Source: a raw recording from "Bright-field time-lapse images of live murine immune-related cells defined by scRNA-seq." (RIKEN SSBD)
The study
Single live mouse cells were filmed in bright field (Nikon Ti2-E, 20x objective), then isolated by an automated cell picker and profiled by single-cell RNA sequencing, which gave each cell its type. One set covers three cell lines (T cell, leukemia, hematopoietic progenitor); the other covers primary peripheral blood mononuclear cells (CD4+ T, CD8+ T and B cells).

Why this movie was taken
It is one of many recordings in a collection pairing live images with sequencing-defined cell types, and was not chosen for any event. It shows one primary CD4+ T cell. Greyscale is transmitted light in one focal plane; there is no reporter, and brightness depends on optical contrast and focus. There are 30 frames, 1 min apart, 0 to 29 min. The field is a 32 x 32 µm crop, enlarged 4x (bicubic) from 100 x 100 px, 0.08 µm per pixel as shown, with fixed contrast and no frames dropped or averaged. The crop appears re-centred on the cell in each frame (inferred), so travel cannot be read from position. No treatment, stimulus or control is recorded; medium, temperature and substrate are unknown.

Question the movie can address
What do the cell's outline, size and internal texture look like over 29 min, and do they change?

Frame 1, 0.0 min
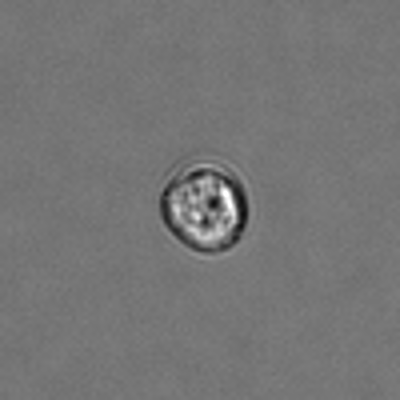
A CD4+ T cell circulates in blood as a small, mostly quiescent helper lymphocyte. A large nucleus packed with condensed chromatin fills most of it, leaving a thin shell of cytoplasm for its mitochondria, Golgi and centrosome. Under the membrane, an actin cortex pulled taut by myosin keeps the cell round. In other work, chemokine or integrin signals break that symmetry, giving a leading edge and a trailing uropod, while antigen receptor signalling drives spreading and, over many hours, growth. Here no stimulus is recorded, so the movie asks how stable one cell's outline, size and internal texture are over half an hour. Sequencing, not shape, supplies its identity.

The cell is now compact and unpolarised. It measures about 7 µm across, as expected for a resting mouse lymphocyte, and its continuous, slightly angular outline carries no lamellipodium, uropod or bleb. The flattened shoulder on one side may be mild cortical unevenness. The mottled interior probably combines chromatin clumps with overlying organelles; the compact dark spot off centre could be a nucleolus, chromocentre or granule, which transmitted light cannot separate. The sharp, unbroken edge and retained contrast suggest an intact cell, although one frame cannot establish viability.

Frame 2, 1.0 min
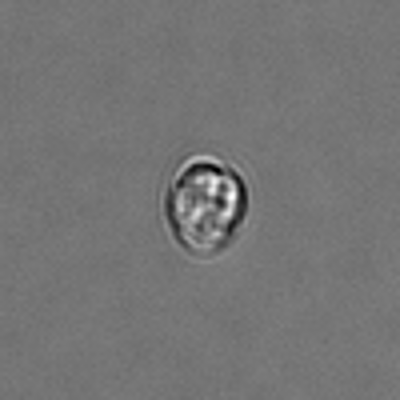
The T cell changes shape within a minute, so its cortex is probably active rather than simply holding it round. The cell has become egg-shaped, about 6.5 by 7.5 µm, with little change in projected area; this fits redistribution of its contents better than swelling or growth. A rounded cap now bulges at one end, set off from the flanks by small notches and including the shoulder that was flattened before. The opposite end tapers. The cap's heavy, haloed rim and the faded rim opposite probably reflect one-sided lighting, since other T cells in this collection are haloed on about the same side, but the outline itself is asymmetric.

Probably, myosin tightens the actin cortex unevenly, and cytoplasm pushes out where it is weaker or where new actin assembles. This could be a broad bleb or early polarisation, but there is no clear lamellipodium or uropod. The interior pattern has also rearranged, and a second dark spot lies beside what is probably the original one. Rolling or tilting of an uneven cell, with some focus shift, could produce much of this too.

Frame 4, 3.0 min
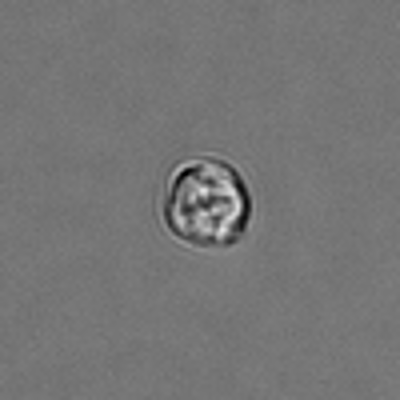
The T cell has given up its egg shape and rounded up again, so the elongation seen a minute into the recording was transient, and early polarisation now looks less likely. The tapered end broadened first and was blunt by 2 min, while the cap persisted at the opposite pole. By 3 min the cell measures about 6.9 by 7.1 µm, with nearly the same projected area, so there is no sign of growth or lasting spreading.

A strongly outlined rim segment, bounded by a notch, now lies about an eighth of a turn further round. The cell may have turned a little, or cortical tension may have relaxed at one site while the membrane bulges at the next; because lighting strengthens the rim on this side, it need not be the same cap. The two dark spots have given way to dark bands that rearrange each minute. Turning, probably with some nuclear deformation or focus change, explains that more easily than chromatin reorganising so fast. Rotation alone would need a cell that is not spherical, so some cortical activity remains plausible.

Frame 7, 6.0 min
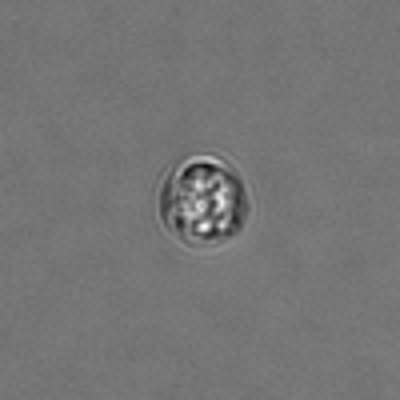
The T cell elongates again and then partly rounds up, so its shape is fluctuating rather than settling after one disturbance. A bulge forms again at the cap's end: by 5 min the cell measures about 6.5 by 7.5 µm, close to the egg shape at 1 min. This recurrence makes sustained, weak cortical activity more likely, with myosin probably squeezing contents toward one region, although repeated tilting of an uneven cell could also present a longer profile. The heavy, haloed rim stays on this same side from 4 to 6 min; one-sided lighting probably strengthens it, so its persistence does not prove a lasting lobe.

By 6 min the cell is about 7.3 µm across again. The mottled core, probably nucleus plus crowded organelles, spans only about 5.5 µm, leaving smooth, low-contrast margins on both flanks. These may be thin cytoplasm or membrane spreading outward without organelles. A change in tilt or focus could equally expose them, and the interior's sharper grain suggests a shifted plane. The single frame does not establish spreading, and the small outline gives no sign of growth.

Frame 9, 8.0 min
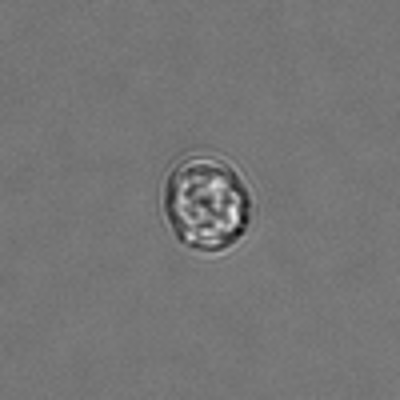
The T cell's thin margins do not grow into a spreading front, so the smooth flanks at 6 min were probably a passing shape, tilt or focus effect. At 7 min the low-contrast zone is most obvious at the end opposite the cap, where the mottled core stops short of a faint, grainy edge. By 8 min textured contents reach that edge and a nearly continuous dark rim encloses the cell, heaviest along one flank.

The cap, still strongly outlined and notched at 7 min, merges into the general contour by 8 min. Cortical tension may have evened out, letting cytoplasm and nucleus refill the periphery, but the cell turning or shifting through the focal plane could also hide the cap and sharpen the rim. The interior now shows a dark centre with branching bands, again too quick a change to read as chromatin remodelling. At about 6.7 by 7.3 µm, the cell remains slightly oval, with no growth and no stable front or rear.

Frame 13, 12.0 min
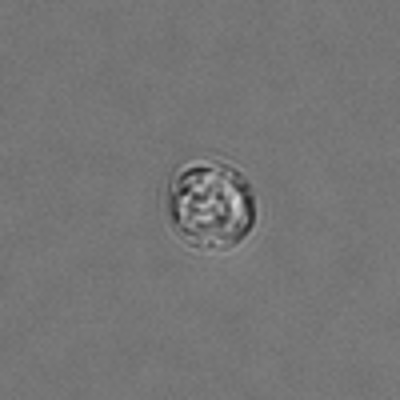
The T cell now pushes out small, short-lived corners, the clearest sign so far that its surface is locally active. At 9 min a blunt corner juts from one shoulder, near a heavily outlined cap. It is gone by 10 min, when only a faint, tiny tuft interrupts the rim at the far end; at 11 min a broader point appears on a flank, then flattens by 12 min. Local actin assembly or brief cortical weakening probably drives these bulges, with myosin pulling them back. With one frame a minute, turning of a single fixed bump remains possible.

The thick dark rim and bright interior at 10 and 11 min probably reflect a shift through focus or a taller, rounder cell, not a thicker cortex. By 12 min a cap-like arc and a faint, grainy opposite margin return on the same sides as at 7 min. A cell that had turned freely would be unlikely to line up again, so refocusing under one-sided lighting now best explains why both came and went. At about 6.7 by 7.2 µm, the cell shows no growth or stable polarity.

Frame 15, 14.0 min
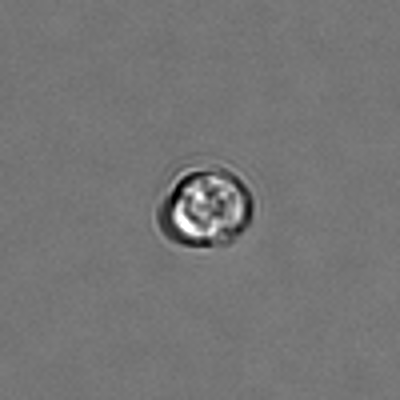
The T cell now pushes a smooth bulge out beyond its rounded body, the clearest protrusion so far. At 13 min a notch opens beside the cap and the interior looks divided into unequal lobes. By 14 min a broad, textureless crescent extends about 1 µm from one flank, while the original dark contour still curves beneath it. The cell measures about 7.7 by 6.3 µm including the bulge, with little change in projected area, so its contents have probably been redistributed without growth.

The mottled core stays behind, as expected if the bulge holds mainly organelle-poor cytoplasm. Myosin-driven pressure may have lifted membrane off the cortex as a bleb, or new actin may be pushing it out as a blunt pseudopod; without an actin marker these cannot be told apart. Turning could have brought an existing bulge into profile. A separate small, round, grainy bump interrupts the rim nearby. The strong rim and bright interior probably reflect focus again. One frame of asymmetry does not establish polarity.

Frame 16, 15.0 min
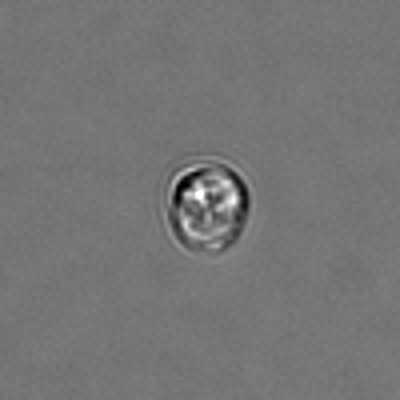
The T cell has lost its one-sided bulge within a minute, so that protrusion did not become a stable front. The cell is now a smooth oval of about 6.4 by 7.3 µm, with its long axis roughly perpendicular to the previous one and little change in projected area. A low-contrast margin now wraps the tapered end, where the mottled core still stops short of the edge. A small bright patch there lies near the position of the earlier grainy bump.

Cytoplasm in the bulge was probably drawn back or spread around this end as cortical tension evened out. In other cells, actin and myosin reassemble under a bleb and retract it over about a minute, which fits but does not exclude a withdrawn pseudopod. An interior bright spot and the dark rim on both shoulders keep similar positions, arguing against a simple quarter-turn in the plane. Tilting or refocusing could still hide the bulge.

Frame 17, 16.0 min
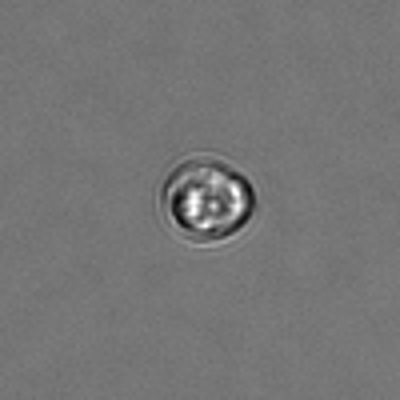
The T cell shifts its long axis by roughly a right angle again within a minute, so the smooth oval at 15 min was another passing shape rather than a return to rest. It now measures about 7.3 by 6.4 µm, with little change in projected area. The tapered end has shortened and lost its bright patch, while a smooth, narrow crescent lies outside a dark inner contour on the shoulder roughly opposite. A strongly outlined cap, set off by a shallow notch, now forms one end of the oval.

Actomyosin tension has probably shifted around the cortex, drawing in one end and letting organelle-poor cytoplasm collect at another. The crescent is shallower than the bulge at 14 min, so it could be a low bleb or a broad actin-driven bulge. Rolling of a lopsided cell could also carry the smooth margin round, and the rearranged bright and dark patches inside fit turning or refocusing. No front persists.

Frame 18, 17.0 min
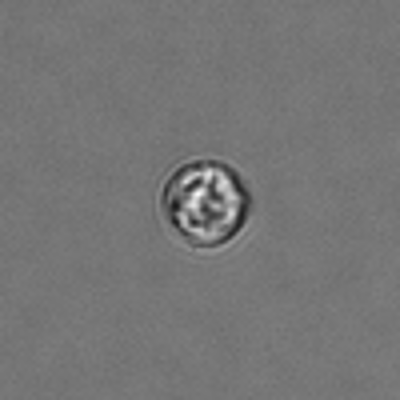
The T cell rounds up again within a minute, while the end that carried the cap narrows to a small, blunt corner. It now measures about 7.0 µm in both directions including the corner, with little change in projected area, so its contents have again been rearranged without growth. The smooth crescent on the opposite shoulder has mostly disappeared as textured contents reach that rim. Only a short remnant of the inner dark contour remains on the neighbouring flank, with a thin margin outside it.

Tension around the cortex has probably evened out, letting nucleus and cytoplasm refill the crescent. The corner, much like the one at 9 min, could be the last of the cap being drawn in or a new patch of actin assembly. Because it lies where the cap was, a remnant is plausible, but a fixed bump rolled into profile would look similar. The interior's finer dark bands and softer contrast suggest a different focal level or tilt, not chromatin reorganisation.

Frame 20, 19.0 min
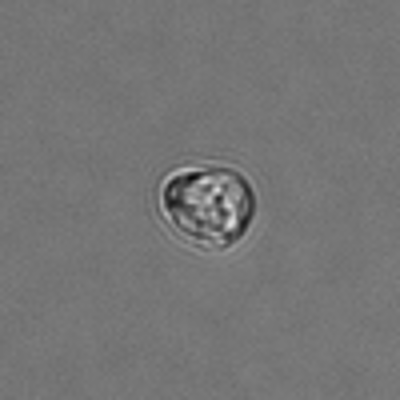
The T cell draws in its small corner, becomes almost circular, then loses its roundness again within the next minute. At 18 min it measures about 6.9 µm across with no corner left, which fits a cap remnant being pulled in by the cortex, though a bump rolled out of profile would look the same. By 19 min it is a rounded triangle of about 7.3 by 6.6 µm, with no clear change in size.

One end now narrows where the rim was darkest at 18 min. It holds a dark pocket around a small bright spot, with most of the mottled core set back behind it. Actomyosin has probably squeezed cytoplasm and perhaps a few organelles into this end while the adjoining flank flattened. A grainy patch also interrupts the rim at another vertex, resembling those at 14 and 15 min. Tilting of a lopsided cell, with the focus shift suggested by the altered halo, could contribute. One frame does not establish polarity.

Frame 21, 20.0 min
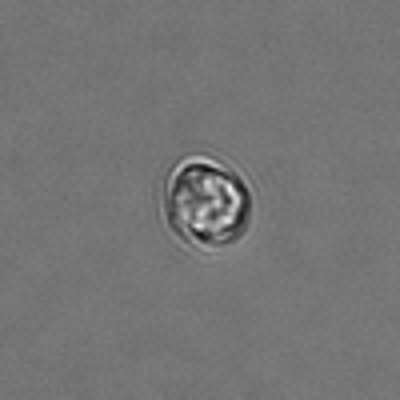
The T cell draws in the narrowed end it had at 19 min, so that asymmetry did not become a lasting front or uropod. The cell is now a compact, lopsided oval of about 6.8 by 7.2 µm including its thin margin, with no clear change in projected area. Textured contents have replaced the dark pocket and bright spot, as expected if the core moved back into that end, and a blunt shoulder with a strong rim now rises beside it.

On the roughly opposite flank, a shallow, smooth crescent lies outside the dark contour of the core, resembling those at 14 and 16 min. Shifting cortical tension has probably squeezed organelle-poor cytoplasm there, as a low bleb or broad actin-driven bulge. A small grainy patch persists near its earlier vertex. This side of the rim has looked faint and grainy through much of the recording, probably because lighting is one-sided, so the patch is only weak evidence against turning. Tilting could still account for the new shoulder and crescent.

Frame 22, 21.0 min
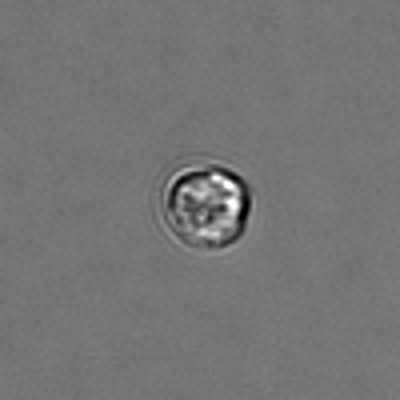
The T cell rounds up again within a minute, so the blunt shoulder and smooth crescent at 20 min were also short-lived. It now measures about 7.1 by 6.7 µm, with little change in projected area. The shoulder has drawn in, and the inner contour that marked off the crescent is gone, with textured contents now closer to that rim. Cortical tension has probably evened out on those sides, letting the nucleus and cytoplasm refill the margin.

The rounding is incomplete: a notched, strongly outlined cap stands out on the flank next to the former shoulder, and the rim kinks slightly where the cap's far side meets the body. The cortex may be letting this segment bulge as its neighbour is pulled in, or the cell may have rolled and brought a lobe into profile. The cap lies on the same side as the one at 16 min, but about a quarter of the way round from the cap of the first minutes, so it need not be that same structure. A repeatedly weak cortical site here is plausible. The dark central bands and bright patches under the cap fit tilt or refocusing, and no stable front or growth appears.

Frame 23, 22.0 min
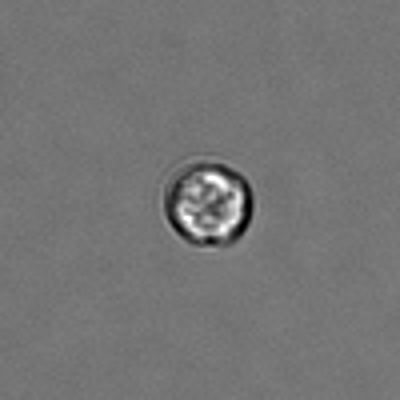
The T cell has smoothed its outline to nearly circular, so the cap at 21 min was again short-lived. The notch and step that set the cap off are gone, leaving a shallow flattening on that side. The cortex has probably drawn the lobe in and evened out tension, although rolling the lobe out of profile would look the same.

A thick dark rim and bright inner ring now surround the cell, as at 10 and 11 min, even along the flank whose edge was faint a minute ago. This probably reflects a focus shift or a taller, rounder shape, so the slightly wider outline, about 7.0 by 6.8 µm, is not evidence of swelling. Rounding is still imperfect: a dark spot marks a slight dent in the rim, where a fainter spot lay at 21 min. That may be a local fold or crowded organelle, and its similar position argues weakly against a large in-plane turn. No front or rear has formed.

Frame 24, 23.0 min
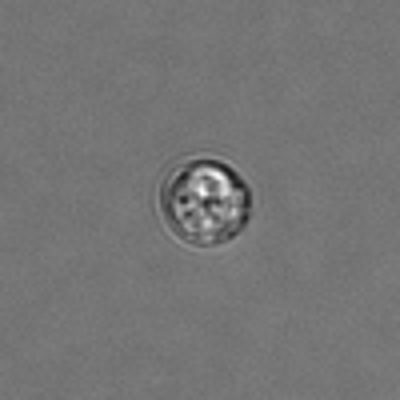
The T cell loses its near-circular look again: a smooth, low-contrast margin now lies outside the dark contour along one flank, while a blunt corner juts from the opposite side. Shifting cortical tension has probably let organelle-poor cytoplasm collect in the margin, as in the crescents at 14, 16 and 20 min, but here it is thinner and wraps further round, with no distinct bulge. The corner adjoins the segment that was slightly flattened at 22 min, which has straightened further, so local tightening beside a weaker or actin-pushed spot is plausible.

The thick rim has faded around much of the cell, supporting focus or cell height, not cortex thickness, as its cause at 22 min. The same change could reveal a margin already present, so spreading is not established. The dented dark spot has gone, and compact dark spots now stand out inside; tilt or refocusing explains this better than new granules. At about 7.1 µm across, the cell shows no clear growth.

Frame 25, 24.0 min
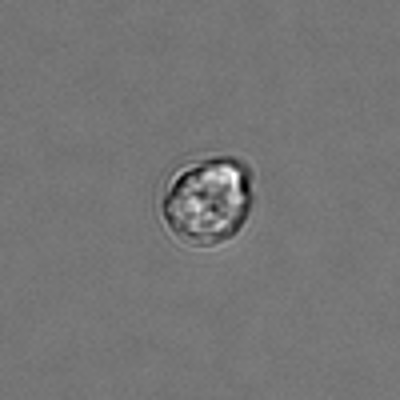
The T cell becomes lopsided again within a minute, reaching about 7.5 by 6.3 µm with little change in projected area, so its contents have been redistributed rather than enlarged. A blunt shoulder now bulges where the rim was straightened at 23 min, while the corner beside it has smoothed away. Actomyosin has probably tightened the newly flattened flank next to the shoulder and pushed cytoplasm into it. A faint, smooth fringe outside the shoulder's dark rim could be a very small bleb or thin actin-driven bulge, or an edge lying out of focus.

The smooth margin has mostly gone from its former flank, where textured contents now approach the rim, but a shallow crescent remains at the end away from the shoulder. Local refilling of the margin fits this, though rolling could carry it partly out of profile. The rearranged dark spots and bright band under the shoulder also fit tilt or refocusing. No lasting front or rear is established.

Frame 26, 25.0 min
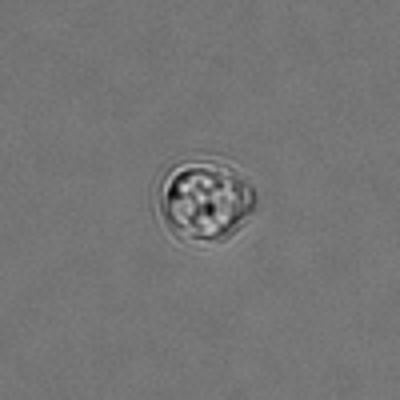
The T cell gathers its broad shoulder into a narrower nub within a minute, giving the clearest teardrop shape so far. The nub extends about 1 µm from a rounded body and lies slightly further round than the shoulder did at 24 min. The flank leading into it has straightened, while the flank flattened a minute ago has rounded out. Actomyosin tension has probably shifted between these sides, squeezing organelle-poor cytoplasm into the nub as the mottled core stays behind.

A bleb, a small actin-driven pseudopod or an early uropod could all look like this, and one frame cannot tell them apart or establish polarity. A compact dark spot near the centre keeps almost the same position. If it is the same structure, it argues against a large roll, although tilt could still bring the nub into profile. Its stronger contrast and the altered halo suggest a focus shift rather than denser chromatin. The cell is about 7.6 µm long including the nub, no longer than at 24 min within the uncertainty, so there is no sign of growth.

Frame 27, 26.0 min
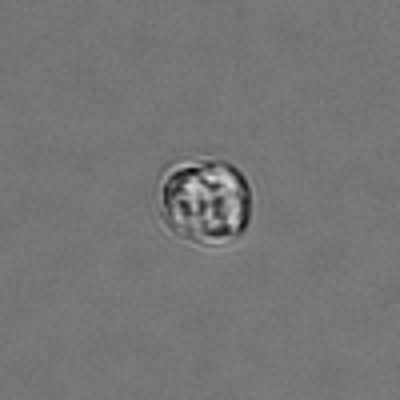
The T cell replaces its narrow nub with a broad, rounded cap within a minute, so the teardrop did not develop into a lasting uropod or front. The cap spans the same side as the nub, carries a heavy rim and meets the body at a notch. The straight flank beside the nub has filled out. Cortical tension around the nub's base has probably relaxed, letting cytoplasm and perhaps part of the core move into a wider lobe. Textured contents now lie closer to that edge. At about 7.2 by 6.9 µm, the cell has redistributed its contents without clear growth.

The notched cap occupies the same side as those at 16 and 21 min. Its return to one place, with the nub there in between, fits a site of recurrent cortical weakness or actin assembly somewhat better than free rolling, although a lobe tilting in and out of profile remains possible. The compact central spot has given way to several dark patches, so the cell has probably tilted or shifted focus, and its steadiness over the previous minute cannot exclude rolling here. A faint, smooth margin remains on the flank beyond the cap.

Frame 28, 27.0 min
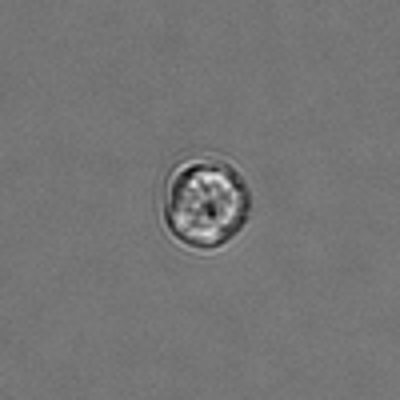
The T cell rounds up again within a minute, and the broad cap of 26 min loses its notch and merges into the general contour. It now measures about 6.9 by 6.8 µm, so its projected size has hardly changed. Cortical tension has probably evened out around the cap, although tilting of a lobe out of profile would look the same.

Rounding is incomplete. The flank that had a faint, smooth margin now has a firm rim with textured contents close behind it, and it steps slightly outward from its neighbour, as if cytoplasm had refilled it or a shallow new bulge had begun. On the former cap side, the mottled core sits back behind a broad, dim band. This may be organelle-poor cytoplasm, but the bright inner ring, as at 10 and 22 min, suggests focus or a taller cell instead. A single compact dark spot again lies near the centre, within about 0.2 µm of its place at 24 and 25 min. If it is the same structure, a focus change or brief tilt hid it at 26 min, and the cell has not rolled far since the shoulder and nub formed. No front or rear persists.

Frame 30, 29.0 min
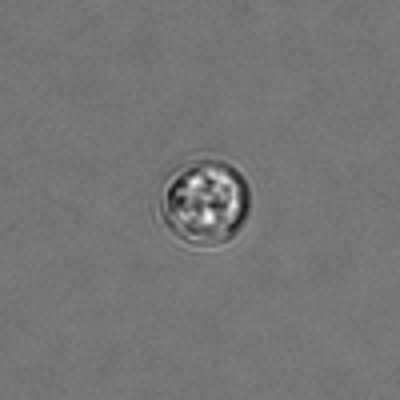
The T cell ends the recording as it began, compact and unpolarised, after one more brief asymmetry. At 28 min a small, blunt corner juts from the former cap side, while the step on the opposite flank smooths out without becoming a bulge. By 29 min the corner is gone, and a thin, smooth margin lies outside the dark contour of the core, roughly opposite it. Cortical tension has probably drawn in the corner and let organelle-poor cytoplasm collect in the margin, although rolling could swap these features in and out of profile. The rearranged dark and bright patches fit tilt or refocusing.

The cell measures about 7.0 µm across, so 29 min brought no clear growth, stable front or uropod. The recurring bulges fit a live, weakly active cortex in an otherwise resting cell, but passive rolling of a lopsided cell remains a real alternative. Shape alone cannot establish quiescence or viability.

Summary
A resting CD4+ T cell is mostly nucleus inside a thin shell of cytoplasm, held round by an actin cortex under myosin tension. Where the cortex weakens, or actin assembles locally, cytoplasm can push out until the cortex pulls it back. This cell stayed about 7 µm across, close to the size found for non-activated mouse blood CD4+ T cells (PMC5532204), but rarely kept one outline for more than a minute or two. It went from compact (0 min) to egg-shaped (1 min), rounded by 3 min, and lengthened again at 5 min. Small corners came and went from 9 to 12 min. A smooth bulge of about 1 µm, apparently free of organelles, appeared at 14 min and was gone by 15 min. The cell was nearly circular at 18 min, a rounded triangle at 19 min, nearly circular again at 22 min, and teardrop-shaped at 25 min. It ended compact at 29 min. No asymmetry became a lasting front or uropod. Shifting cortical tension probably drove these changes, although a lopsided cell rolling passively could produce some of them.

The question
The movie answers the question partly. Size is the clearest part: projected area stays near 37 µm² with no upward trend, although faint edges make single frames uncertain by about a tenth, so there is no clear growth or lasting spreading. Volume is not measured. The outline does change, alternating between near-round (18, 22, 23 min) and asymmetric (1, 5, 14, 19, 25 min). Other CD4+ T cells in the collection reshape at least as much, while a B cell from the same plate stays nearly circular, with about half the variation in radius, so the changes are not just imaging noise. The interior stays mottled, but after a minute its pattern resembles the previous one hardly more than one from many minutes away. The round B cell's texture also shifts, so interior change need not accompany deformation. Tilt and focus could cause it, so one focal plane cannot show whether organelles or chromatin moved. Nor can it fully separate active deformation from rolling.

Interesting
1. Smooth margins repeatedly form outside the mottled core (14, 16, 20, 23, 29 min). They could be blebs or blunt actin-driven pseudopods. I am moderately confident that they are organelle-poor cytoplasm, but not of the mechanism. Blebs elsewhere expand in 10–30 s and retract over 1–2 min (PMC4632591), too fast for this frame interval to resolve. Membrane and F-actin reporters filmed every few seconds would show whether actin is initially absent. Blocking myosin would help; blocking Arp2/3 alone could mislead, because partial Arp3 loss itself makes primary T cells bleb (PMC7028084).

2. Corners, nubs and notched caps favour one side (9, 11, 16, 17, 21, 23, 25, 26, 28 min), although the bulge at 14 min and the narrowed end at 19 min lie elsewhere. This could be a site of repeated cortical weakness, perhaps near an indented nucleus or the centrosome. A dark spot returning to the same place at 24, 25 and 27 min argues weakly against large rolls then. Confidence is low. The heavy, haloed rim of the first minutes is a different matter: it keeps to another side, and other T cells share a similar one-sided halo, so it is at least partly lighting. Three-dimensional imaging with nuclear and centrosome labels would tell.

3. Asymmetries usually fade within a minute or two. The cell may be weakly excitable but lack a cue to stabilise polarity. Confidence is low, since rolling is not excluded. Filming gently tethered cells, with fixed cells as a passive control, then adding chemokine on ICAM-1 would test this.

